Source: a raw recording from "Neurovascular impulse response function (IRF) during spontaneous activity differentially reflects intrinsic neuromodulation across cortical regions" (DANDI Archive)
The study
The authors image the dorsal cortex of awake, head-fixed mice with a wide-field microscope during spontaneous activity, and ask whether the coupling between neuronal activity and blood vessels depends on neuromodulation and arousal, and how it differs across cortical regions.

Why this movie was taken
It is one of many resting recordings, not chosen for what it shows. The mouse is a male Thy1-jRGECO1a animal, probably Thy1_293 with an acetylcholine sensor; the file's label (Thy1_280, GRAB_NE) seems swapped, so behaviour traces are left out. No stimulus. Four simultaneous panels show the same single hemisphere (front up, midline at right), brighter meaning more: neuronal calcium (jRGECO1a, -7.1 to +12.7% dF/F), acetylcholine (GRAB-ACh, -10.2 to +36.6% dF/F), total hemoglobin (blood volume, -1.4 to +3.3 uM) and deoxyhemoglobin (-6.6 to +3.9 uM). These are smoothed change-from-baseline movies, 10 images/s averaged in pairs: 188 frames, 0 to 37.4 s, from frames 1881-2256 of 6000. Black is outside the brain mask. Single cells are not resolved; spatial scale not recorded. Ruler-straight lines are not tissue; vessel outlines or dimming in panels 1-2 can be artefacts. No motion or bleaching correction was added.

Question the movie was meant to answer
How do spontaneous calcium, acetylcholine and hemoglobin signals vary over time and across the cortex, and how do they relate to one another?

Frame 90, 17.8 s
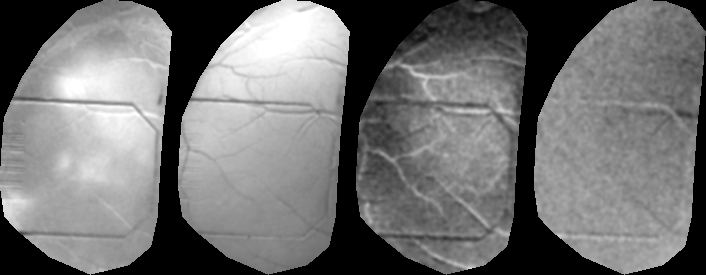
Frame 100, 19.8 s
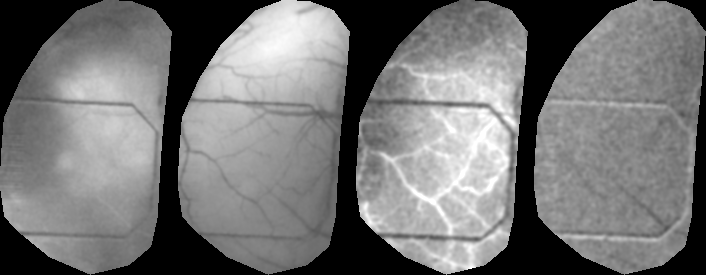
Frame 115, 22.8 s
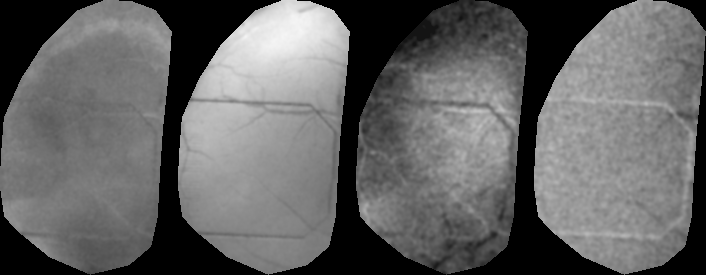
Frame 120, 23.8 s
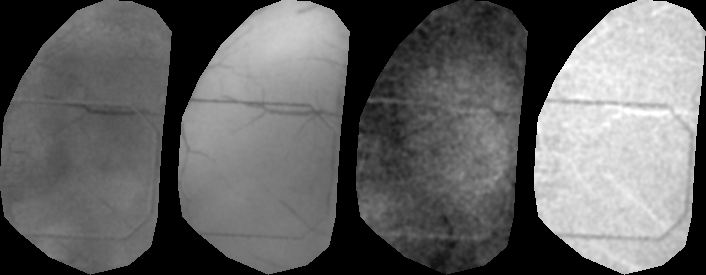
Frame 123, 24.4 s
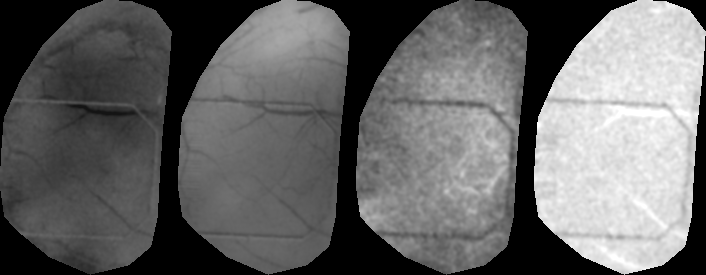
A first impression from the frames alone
Oxygenation differs along one draining vein and between its tributaries, with a possible front moving toward the midline. Seen: at 17.8-21.2 s the medial end and a medial tributary stay low in deoxyhemoglobin while the more lateral trunk blends with tissue. At 23.4 s the lateral trunk is already high while the midline end is still slightly low; by 23.8-24.4 s the trunk and a lateral tributary are high. At 27.6-28.0 s again only the lateral trunk is high, and at 28.8 s one medial tributary is low, about 1.4 s after the medial burst. At 29.8-35.2 s the midline end is also high. Inference: each tributary reports the supply-demand balance of its own territory, and the trunk shows blood from different territories mixing or passing through. This could separate a local oxygen surplus from the nearly uniform tissue deoxyhemoglobin signal.

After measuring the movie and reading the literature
Vein oxygen mostly magnifies shared tissue changes
In resting awake mice the oxygen level in surface brain veins mainly magnifies changes shared with the surrounding cortex, by a different amount at each point along the vein; that each stretch follows its own patch of cortex, or that a front of blood moves toward the midline, is not shown for this vein.

The clearest negative comes first: the claimed front is not established. In this vein the trunk's past predicts the medial end no better than its future does (R2 0.86 for both), and single rises and falls show no steady order. Flow direction and speed cannot be tested in this recording.

What is seen is a real difference along the vein. Trunk and medial end swing by about 1 uM against adjacent tissue, far above sham paths. The medial end stays low until about 23 s while the trunk is nearly neutral; at 23.4 s the trunk is high and the medial end only reaches tissue level; by 24-25 s they agree. The low medial tributary at 28.8 s is a single frame.

The strongest general statement is modest. Vein contrast rises with tissue deoxyhemoglobin in 21 of 22 half-veins (11 recordings, 6 veins, 3 mice), while matched sham tissue paths have no gain; yet the fit is good (R2 at least 0.6) in only 13 of 22. A vein therefore magnifies a shared change, probably because it holds more blood per pixel (untested). Does each stretch follow its own tissue? Own tissue beats whole-field signal in 16 of 22, usually narrowly, and beats tissue beside the other half in only 13 of 22. End-to-end differences follow local tissue in 9 of 11, but not for this very vein in the second run (r=-0.01). In the main movie local tissue accounts for most of the difference at 17.8-21.2 s and half or less around 23.4 s. Different gain along the vein remains a serious rival.

Weak transit is still possible. The medial third lags by 0.15 s here and 0.09 s in the second run, above a 0.03 s null, and net time order favours lateral to medial in 9 of 11 recordings. The lag is shorter than one 0.2-s frame.

Territory reporting is only partly supported: p=0.004 here, p=0.068 in the second run; the link to calcium does not repeat, nor does the trunk's residual map.

Clipping affects the medial end in up to 59% of frames in the late window. Averaging, smoothing, scatter and the short excerpt may distort gain and timing; motion at the neighbouring edge explains little of the residual.

The nearest paper opened, PMC7289453, already describes oxygenation passing down to venules and out-of-phase inflow in anesthetized mice. What is left is a spontaneous example in large veins of awake mice. The record's abstract does not treat single veins; the paper was not found.

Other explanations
1. Front carried by blood toward the midline. Needed: order within the claimed vein beyond tissue, event by event, and flow direction. Against: equal past/future prediction in the claimed vein, no event order; flow direction cannot be tested here. For: lag 0.15 s (main) and 0.09 s (second run); trunk delayed 0.2 s gives in-sample medial R2 0.85 to 0.90 (main) and 0.66 to 0.93 (second run); net asymmetry 9 of 11, medial end alone 8 of 11. Real weak through-flow delay about 35%; main cause of the 23.4-s picture about 10-15%.
2. Tributaries report their own territories. For: own minus other r 0.27, p=0.004 in main; 9 of 11 difference tests. Against: second run 0.08, p=0.068; this vein's difference r=-0.01 against adjacent tissue there, although r=0.41, p=0.006 against larger medial and lateral discs; T residual map r=-0.26 between runs. Calcium version: r -0.34 to -0.37 in main, absent in second run (0.03, -0.09, -0.01). Calcium-specific form about 20%.
3. Motion or the straight edge. Line amplitude correlates -0.06 to 0.27 with residuals, though -0.44 to -0.72 with raw contrast (shared with global HbR). Veins without an edge behave similarly. Under 10% as main cause.
4. Different gain along the vein (depth, calibre, clipping, scatter) with one shared signal. Fits the small advantage of own over global tissue. About 35% as main cause of the along-vein difference, rising if clipping is included.

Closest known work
NEAREST: PMC7289453 (opened at passages). Single-vessel photoacoustic imaging, anesthetized mouse: oxygen-saturation changes spread from arterioles to capillaries to venules (venule trough about 0.3 s after arteriole); longer second-stage venule dips put down to probable out-of-phase inflow. Same: vein timing and mixing. Differs: stimulus, anesthesia, microvessels. Left as new: only a spontaneous, awake, large-pial-vein example, with the front and mixing unproven.
PMC11931294 (opened at passages): awake mice, locomotion; large draining veins differ from whisker-region artery and vein, in passages mainly about total hemoglobin, not position along one vein.
PMC10362155 (opened at passages): venule centre-line speed 2.4 mm/s on average; context only.
PMC4922613 (not opened; abstract): local plus global hemodynamic components in awake mouse visual cortex.

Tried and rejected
- Absolute-signal cross-correlation: lag 0-0.02 s, dominated by global HbR.
- Position-wise run failed, rerun; its interpolation favours half-frame lags, so integer lags with parabola, null and injection were used. Null or injection failed for two weak veins of rec_16123989; four recordings lie near their null.
- Residual maps: specific-looking in main, mostly one midline-lateral map in the second run.
- Calcium by territory, 0-3 s: inconsistent.
- Own-tissue claim tested against global and other-half tissue: narrowed.
- Cannot be run here: flow direction, speed, vessel calibre, behaviour (traces withheld), scale.
- Processing: the display limits clip vein values; 0.2-s averaging is coarser than the 0.1-s lags; 1.5 px smoothing and scatter mix vein with tissue; HbR is estimated with a baseline and a light-path model. These could distort gain, contrast and lag, but sham paths show they do not create the vein gain alone. A 37.6-s excerpt has few independent events.

